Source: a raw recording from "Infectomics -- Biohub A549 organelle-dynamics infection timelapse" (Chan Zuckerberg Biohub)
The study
Live A549 human lung adenocarcinoma cells carrying a fluorescent organelle reporter were imaged in 3D over time on Mantis, a correlative label-free and light-sheet microscope. With this marker the collection compares uninfected cells (12 fields), Zika virus at MOI 5 (6 fields) and dengue virus at MOI 5 (12 fields).

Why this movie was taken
It is one uninfected control field, well B1, with no virus or vehicle added. It was not chosen for what it shows and may be uneventful. Top panel: fluorescence, green = G3BP1, a cytosolic protein that gathers in stress granules. The archive lists a viral sensor (magenta), but this well shows only background there, so its cells appear to lack it. Bottom panel: label-free phase of the same field, a single plane. 44 frames, 27.6 min apart, 4 h to 23.8 h after the other wells were infected (taking the archive's time as the first frame); 0.183 µm per pixel. Fluorescence is a projection that may not span the whole cell depth, shown at fixed contrast with gamma 0.7; the brightest parts can saturate. Bleaching, drift and focus are uncorrected. Other B1 fields may overlap this one.

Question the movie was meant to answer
Without virus, how do G3BP1 distribution and brightness, and cell shape, position, division and survival, behave over about 20 h, as a baseline for the infected wells?

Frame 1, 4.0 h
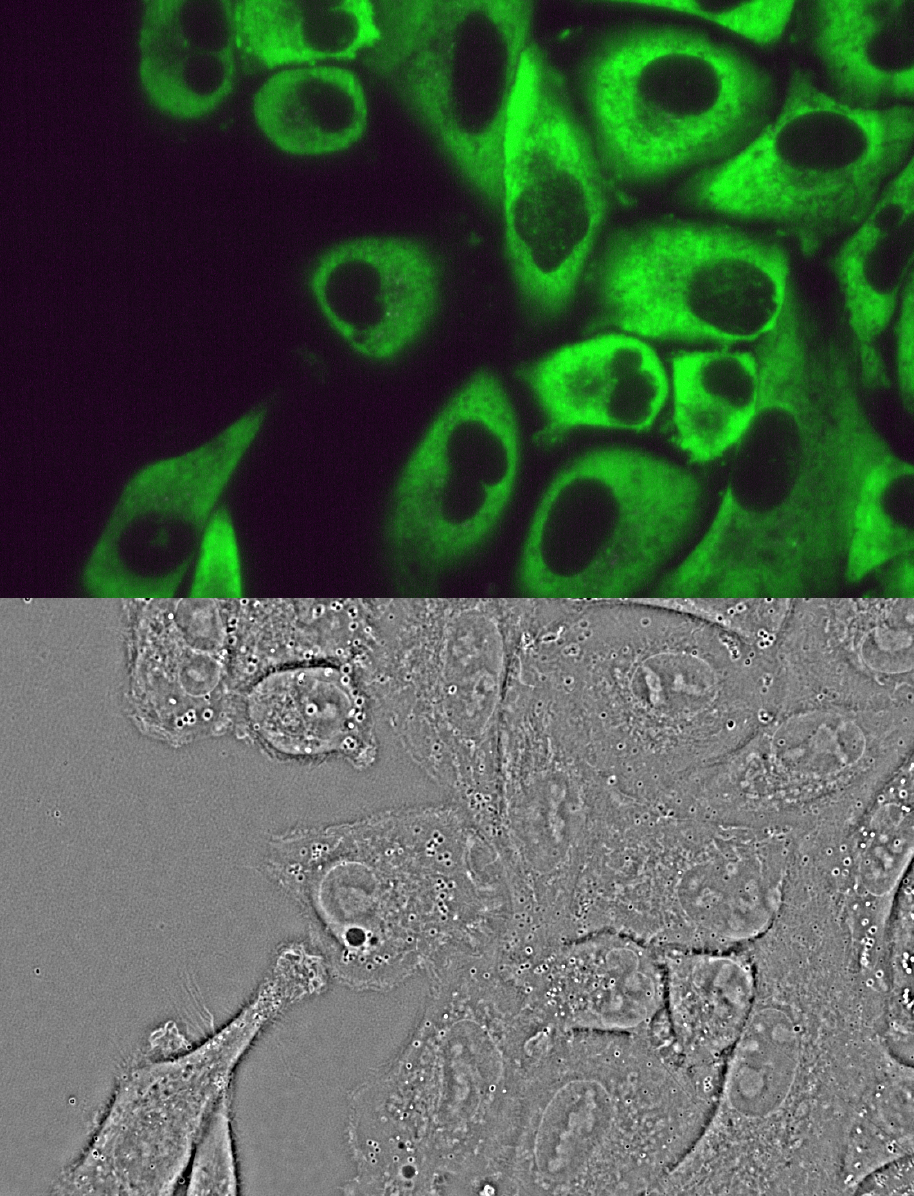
These A549 cells are unstressed epithelial cells, with G3BP1 spread through the cytosol and largely kept out of the nuclei. G3BP1 is an RNA-binding protein. From other work, when translation initiation stalls and ribosomes run off, the exposed mRNA lets G3BP1 condense with it into stress granules within tens of minutes. Flaviviruses can trigger or suppress this response, so this uninfected well shows what the reporter and the cells do on their own.

At 4.0 h no cell holds clear stress granules; the faint specks in a few cells are too small and dim to call. Reporter level differs severalfold between neighbours, probably from unequal expression and cell thickness. The compact, bright adjacent pair may be thicker cells, perhaps recent daughters, though no division has been seen.

The cells form a patchy sheet bordering open substrate. Phase shows intact nuclei with prominent nucleoli, and cytoplasm studded with refractile droplets or vesicles. The edge cell spreads a thin lamella well beyond its G3BP1 outline, where the cytosol is thin or outside the projected depth. Below it, an elongated cell reaches toward it with a narrow process, and fine filaments beside that process are probably retraction fibres. Several nuclei are indented or lobed, and none of the cells is evidently in mitosis or dying.

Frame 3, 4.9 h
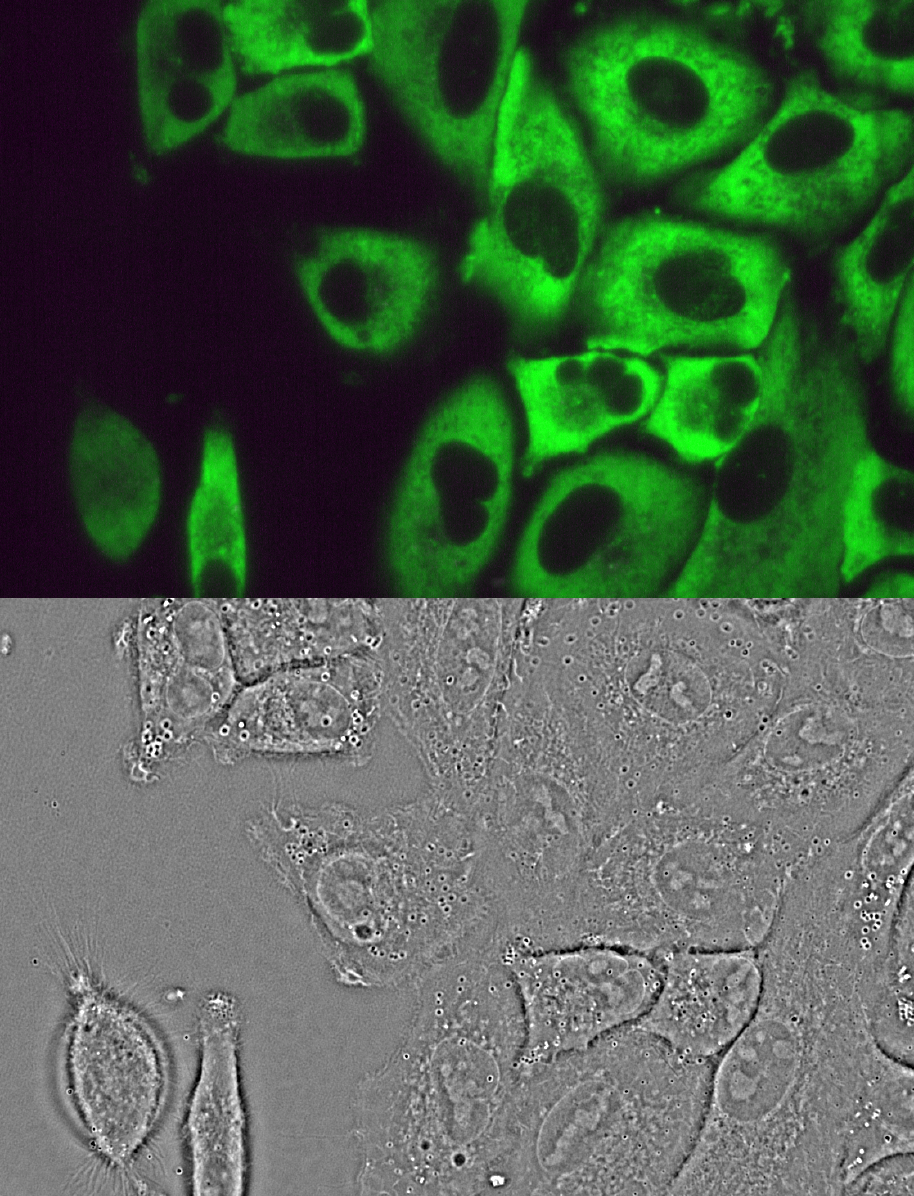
The elongated cell at the sheet's free edge is probably entering mitosis. It still had a broad ruffling front at 4.5 h, but by 4.9 h it has pulled in to a compact spindle, leaving retraction fibres at both ends that keep it tethered to the substrate. Its G3BP1 now fills the body with no nuclear shadow, and phase shows no clear nuclear outline or nucleoli, as expected once the nuclear envelope breaks down and cytosolic protein mixes through. Chromosomes are not resolved, so retraction with the nucleus outside the projected depth remains possible. Its narrow neighbour stays extended and advances into the open space.

Elsewhere, the small rounded cell in the upper cluster flattens against its neighbours. The bright pair become more angular while their lobed nuclei change outline; a dimmer patch beside each nucleus probably marks Golgi and centrosome, which exclude G3BP1. Even through this reshaping, no clear stress granules form.

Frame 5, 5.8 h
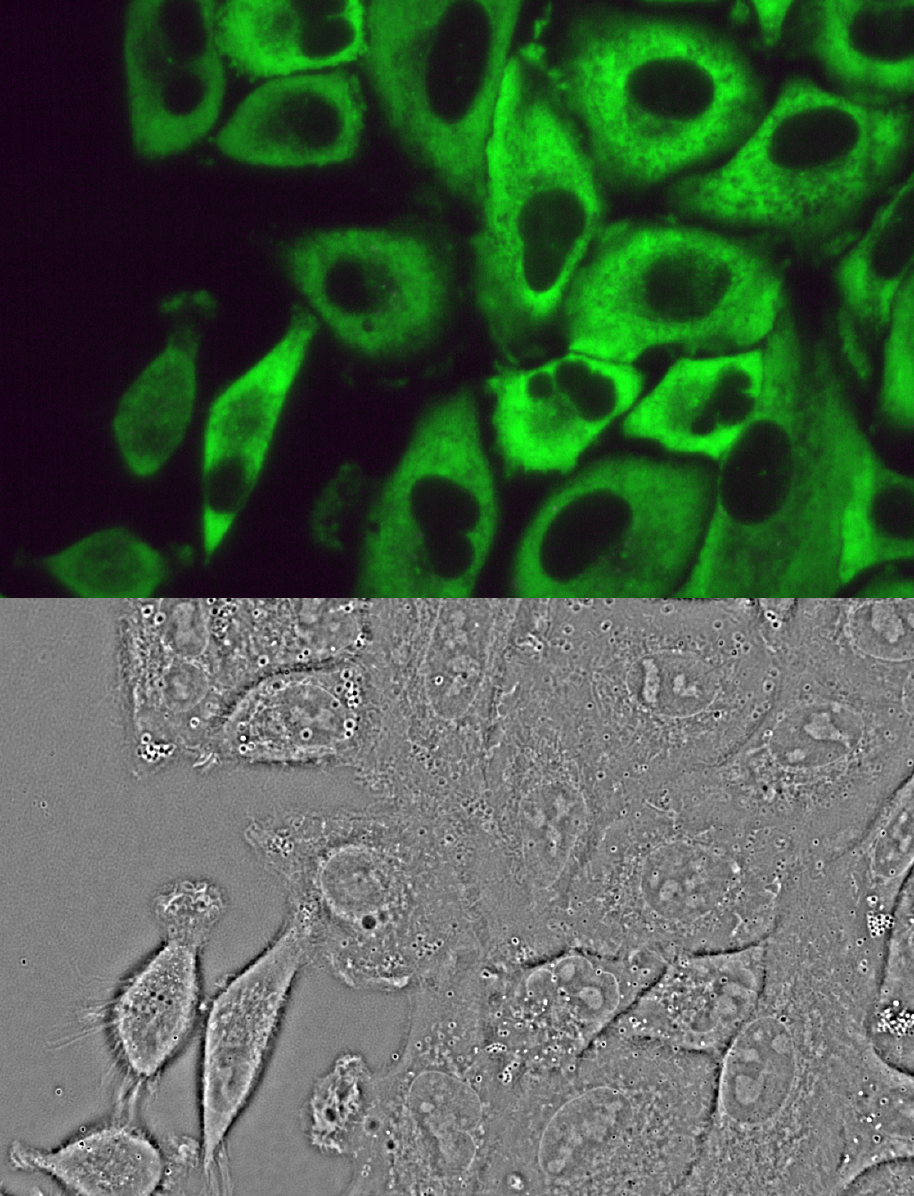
The elongated cell at the free edge has divided, confirming the mitosis suspected earlier. By 5.4 h two similar-sized, compact daughters lay end to end along the mother's tethered long axis. That fits work in other adherent cells, where retraction fibres help orient the spindle. By 5.8 h both have elongated and put out ruffled protrusions at their outer ends, so adhesion and polarised spreading return within about half an hour. Thin strands between them could be retraction fibres or a residual midbody bridge. Neither daughter shows a clear G3BP1-free nucleus yet; the re-forming nuclei may be small and hidden by overlying cytosol.

Their neighbour swings its ruffling front toward the lamella-bearing edge cell and reaches it, its nucleus trailing near the narrow rear. The tip ruffle shrinks there, possibly contact inhibition. A ruffle also rises at the margin of the lower edge cell, while the bright pair spread and partly separate. Despite division and migration, G3BP1 stays diffuse.

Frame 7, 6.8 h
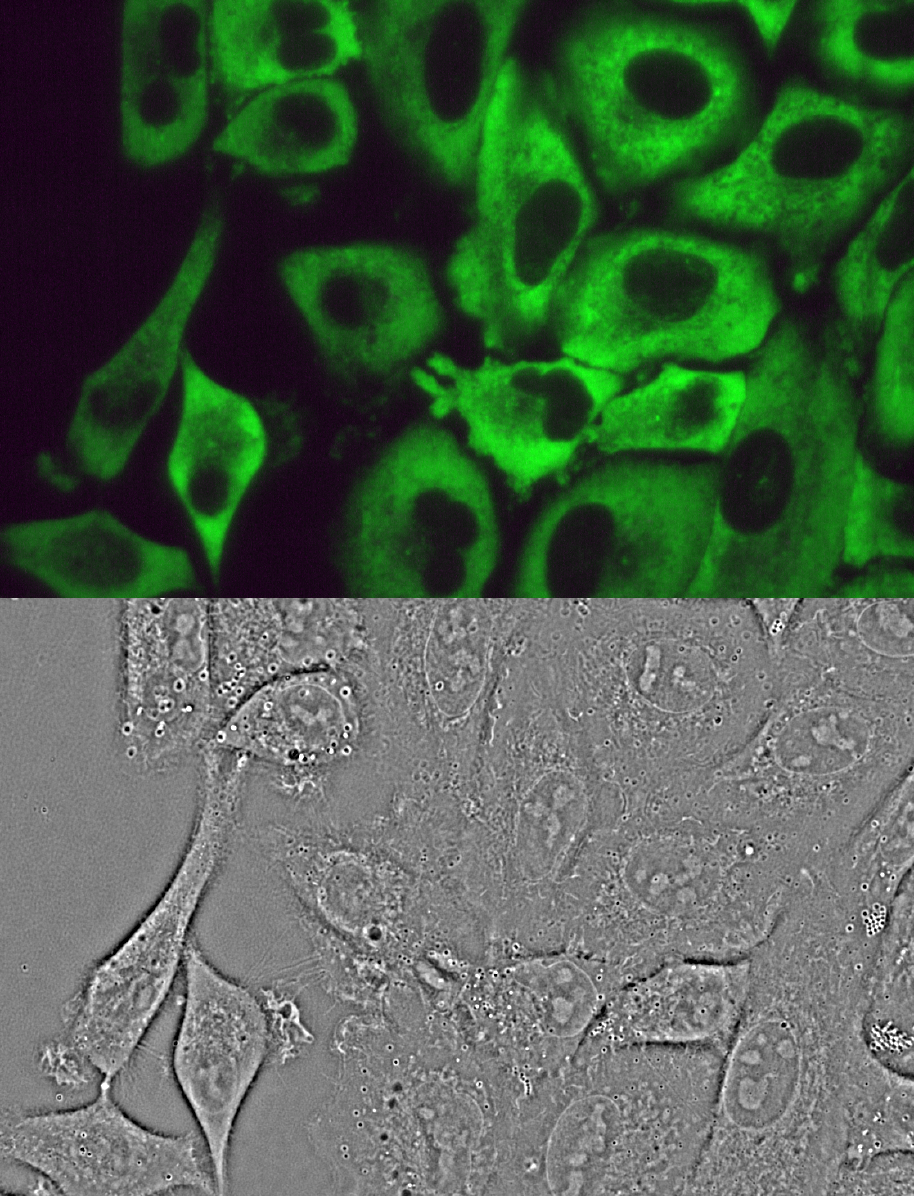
The new daughters are rebuilding interphase architecture while still joined. By 6.8 h each shows a dimmer nuclear region, so nuclei have re-formed and again exclude G3BP1, though overlying cytosol blurs the contrast. A thin strand with a refractile dot between them is probably the intercellular bridge and midbody, so final abscission may not have happened. The upper daughter has stretched until its tip meets the upper cluster; its ruffled front shrinks there, while a ruffle appears near its rear.

Their neighbour withdraws from the edge cell by 6.3 h, then raises a new ruffle on its side facing the gap. This repolarisation strengthens the earlier suggestion of contact inhibition of locomotion, probably a local loss of Rac-driven actin assembly at the contact.

One of the bright pair pushes G3BP1-filled, finger-like lobes into a narrow gap; their form suggests cytosol-rich protrusions or blebs, but the driving force is unresolved. None of this remodelling brings clear stress granules.

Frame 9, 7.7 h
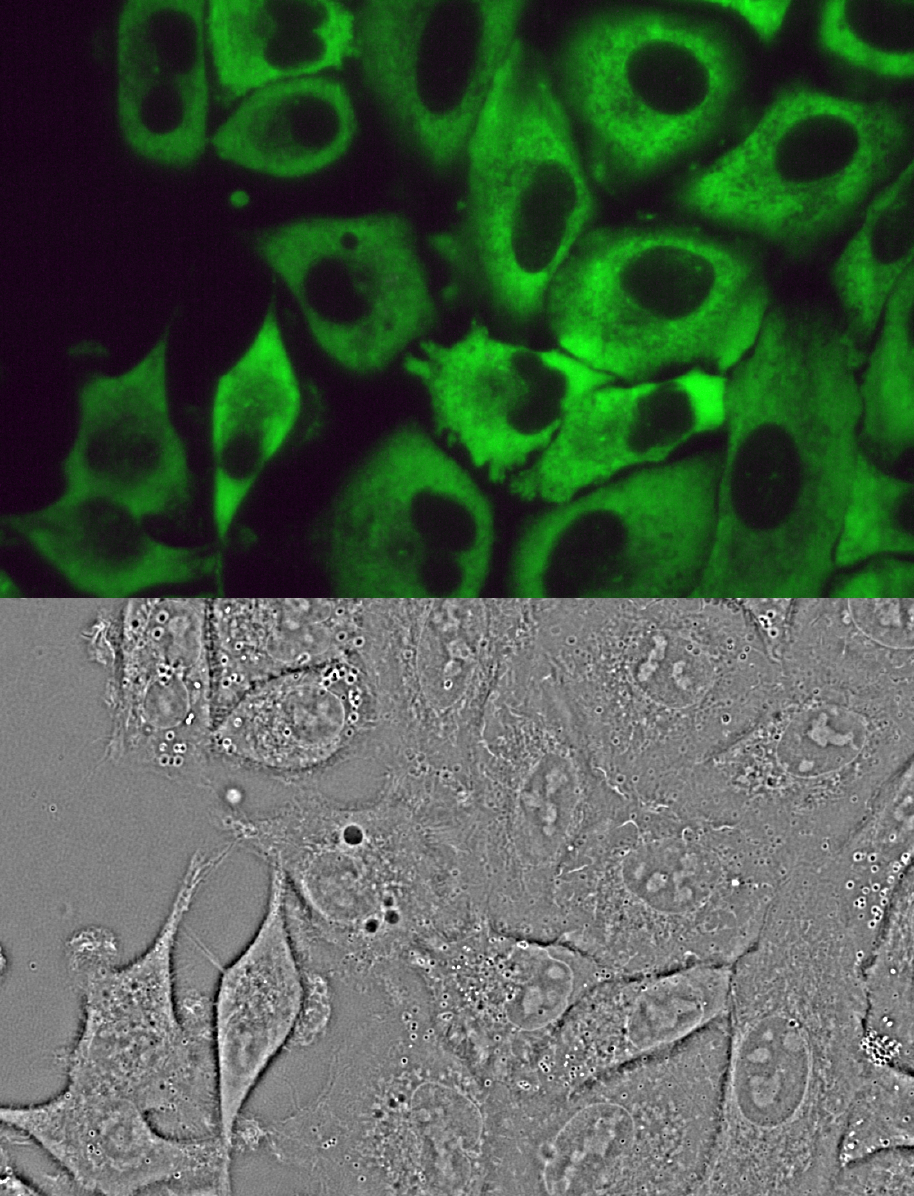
The upper daughter has given up its long reach toward the upper cluster. By 7.2 h its tip has let go and it has recoiled to a compact spindle trailing retraction fibres, probably as actomyosin tension outpulled weak tip adhesions. The refractile dot still sits on the strand between the sisters then, so they were probably still joined. By 7.7 h the upper daughter has spread again, ruffling and pressed broadly against its sister, and the overlap hides the bridge, so abscission remains unresolved.

The narrow cell crosses the gap and touches the edge cell again, its nucleus still rearward. Its leading tip shows small G3BP1-containing blebs or ruffles at 7.2 h, tapers by 7.7 h, and a side ruffle persists.

The edge cell has gained a large, round, phase-dark vacuole that excludes G3BP1. It probably holds fluid; since a ruffle stood on that side at 7.2 h, a macropinosome is plausible. A round G3BP1-positive body in the open space may be a shed cytoplasmic fragment.

One of the bright pair extends along its partner's flank, with a distinct boundary kept between them. G3BP1 stays diffuse; the few faint specks are not convincing stress granules.

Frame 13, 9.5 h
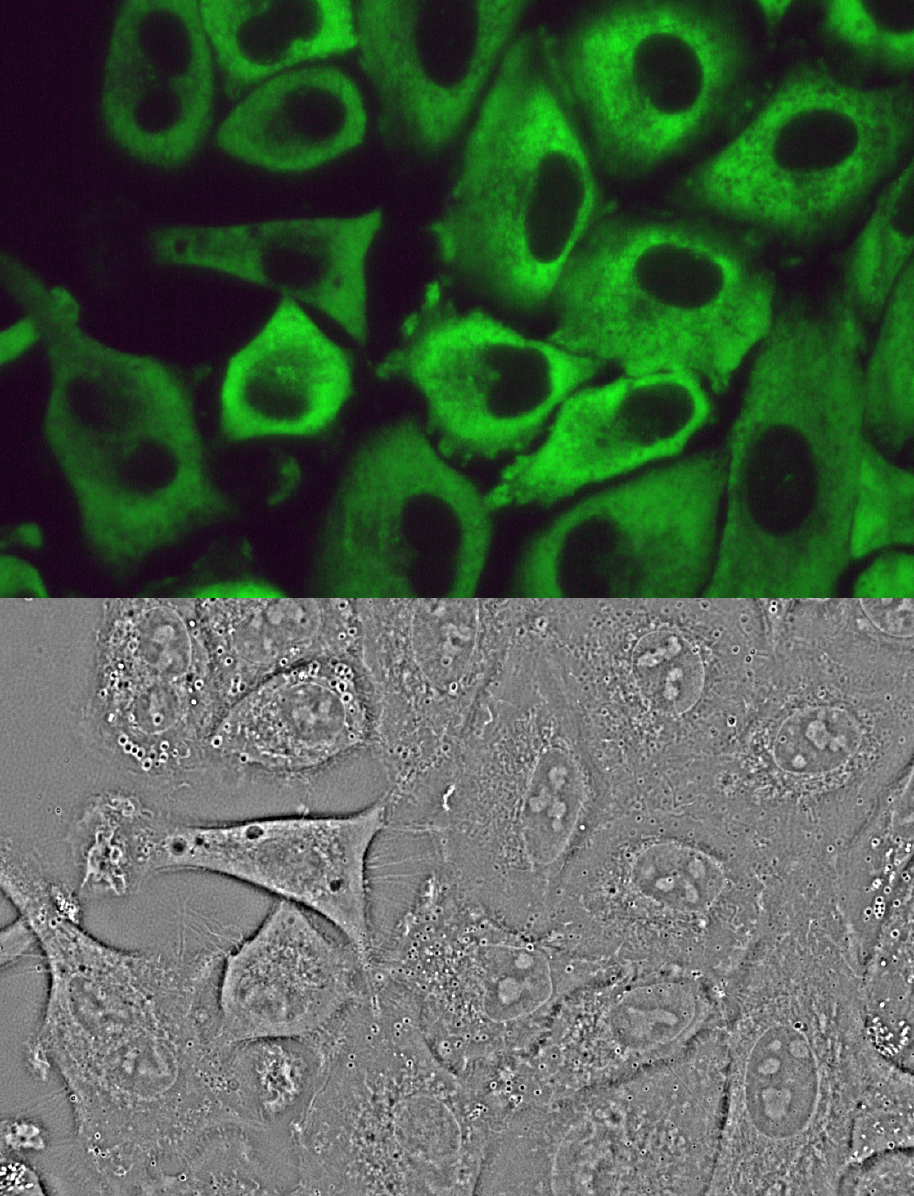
The two open-edge cells repeatedly rebuild their polarity, probably as adhesion and actomyosin contraction compete. The narrow cell leaves the edge cell and by 8.1 h pulls into three arms, ruffling at one tip. By 8.6 h its long tail has drained of visible G3BP1 to a thin thread, and by 9.1 h that too is gone and the cell has collapsed into a teardrop. By 9.5 h it has respread into a compact polygon touching the edge cell. The edge cell withdraws from the sheet, leaving retraction fibres and a concave rear, and by 9.5 h extends a ruffled front into open space. Its large vacuole has shrunk, compatible with a maturing macropinosome, though no uptake was seen.

The sisters already share one outline at 8.1 h, under three hours after cleavage, and keep it to 9.5 h, with two nuclei and no visible boundary. Close overlap is possible, but so is regression of their unsevered bridge into a binucleate cell; whether they separate again will help decide.

The narrow cell shows a few tiny G3BP1 specks beside its nucleus at 8.1–9.1 h, but nothing resembling a sustained stress-granule response, despite drastic reshaping.

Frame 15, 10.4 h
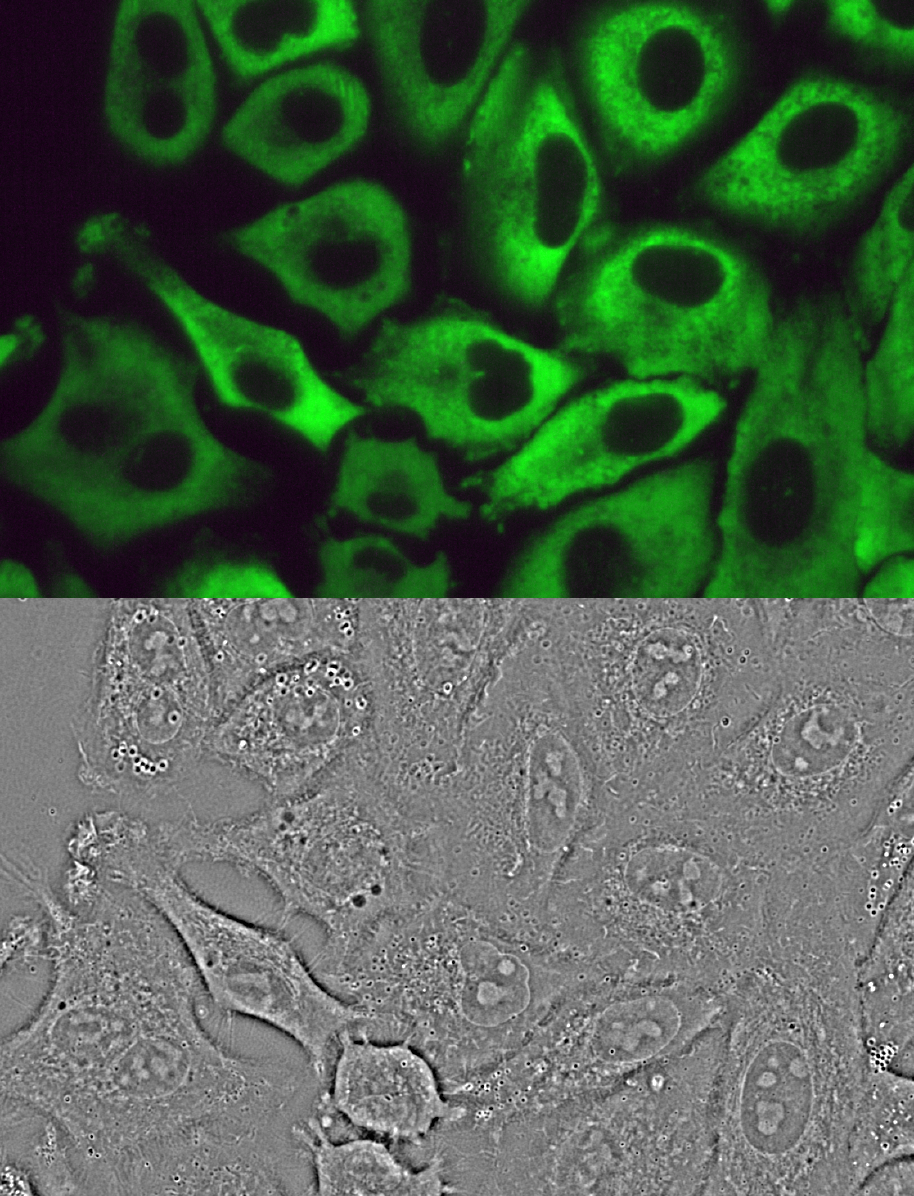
A second cell, the flat one below the bright pair, goes through mitosis. By 10.0 h it has rounded up on retraction fibres, with G3BP1 throughout the body and no sharp nuclear shadow. The faint dim patch at its centre may be chromosomes excluding the protein. By 10.4 h two compact daughters sit side by side, already with dim nuclei and small peripheral protrusions, so rounding, cleavage and the start of nuclear re-formation fit within about an hour.

The edge cell reverses: its open-side front narrows to a tail by 10.0 h, then shortens as the cell spreads flat against the sheet. The narrow cell instead sends a long, ruffle-tipped arm into that space.

The earlier sisters remain one outline with two adjacent nuclei, and they retract their long arm and flatten as a unit. This favours binucleation after failed abscission, though no membrane marker confirms it.

The narrow cell still has a few tiny perinuclear specks, but neither division nor reshaping triggers clear stress granules.

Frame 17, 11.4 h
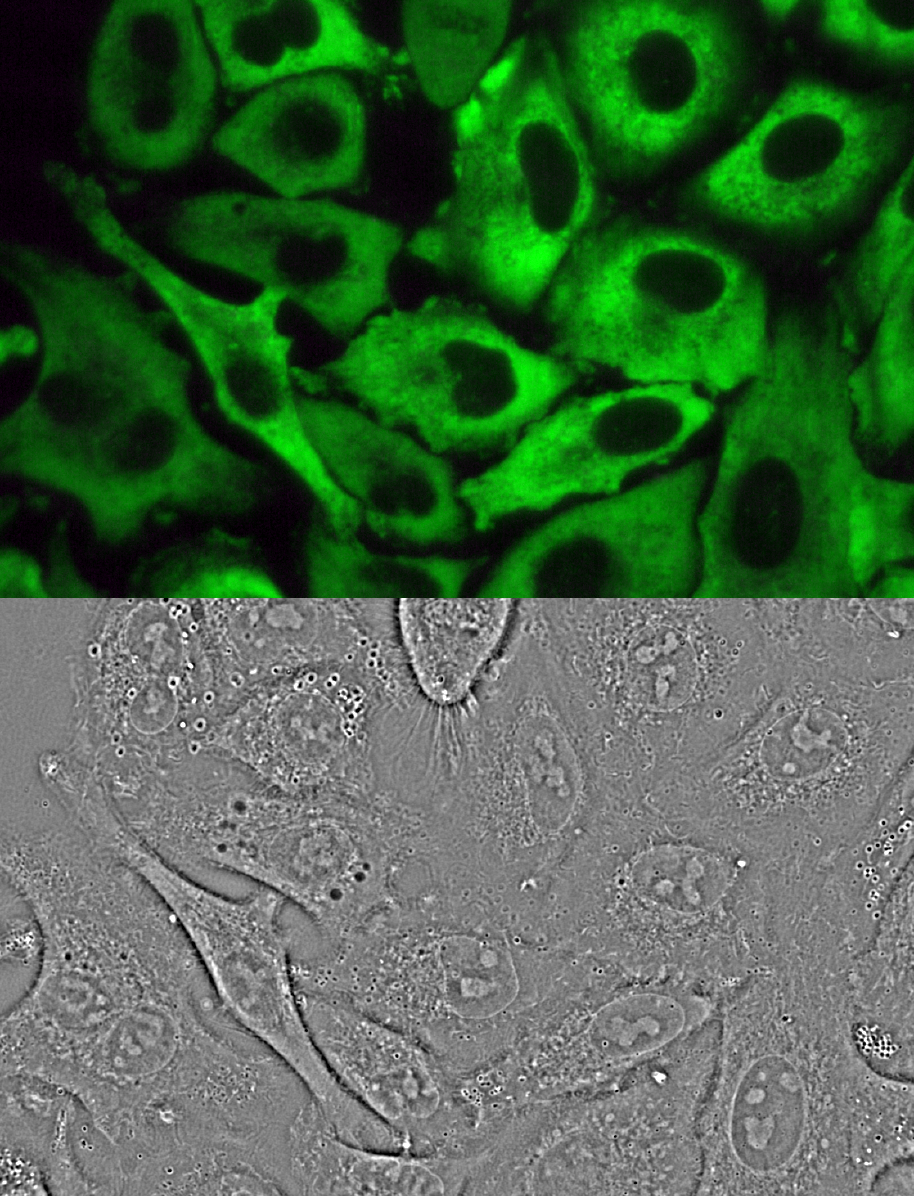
A third cell, at the upper edge of the field, is in mitosis. It was still flat with a clear nuclear shadow at 10.9 h, but by 11.4 h it has retracted into a thick, smooth body, with retraction fibres fanning over the ground it left. G3BP1 fills its visible part, as in the earlier divisions, except for a dim, jagged band lying across the body. That band is probably chromosomes at or nearing metaphase, so rounding and nuclear breakdown took under half an hour. Its neighbour pushes bright G3BP1-filled lobes along the facing side, probably spreading into the freed space.

The recent daughters respread quickly. By 10.9 h the upper one has flattened and elongated away from its sister, with G3BP1 clearly excluded from a nucleus that again shows nucleoli. A refractile dot between them is probably the midbody, so abscission may be pending. The narrow cell extends its rear toward that junction while a new side ruffle grows.

The earlier sisters still share one outline with two nuclei, further favouring binucleation. G3BP1 remains diffuse throughout, without clear stress granules.

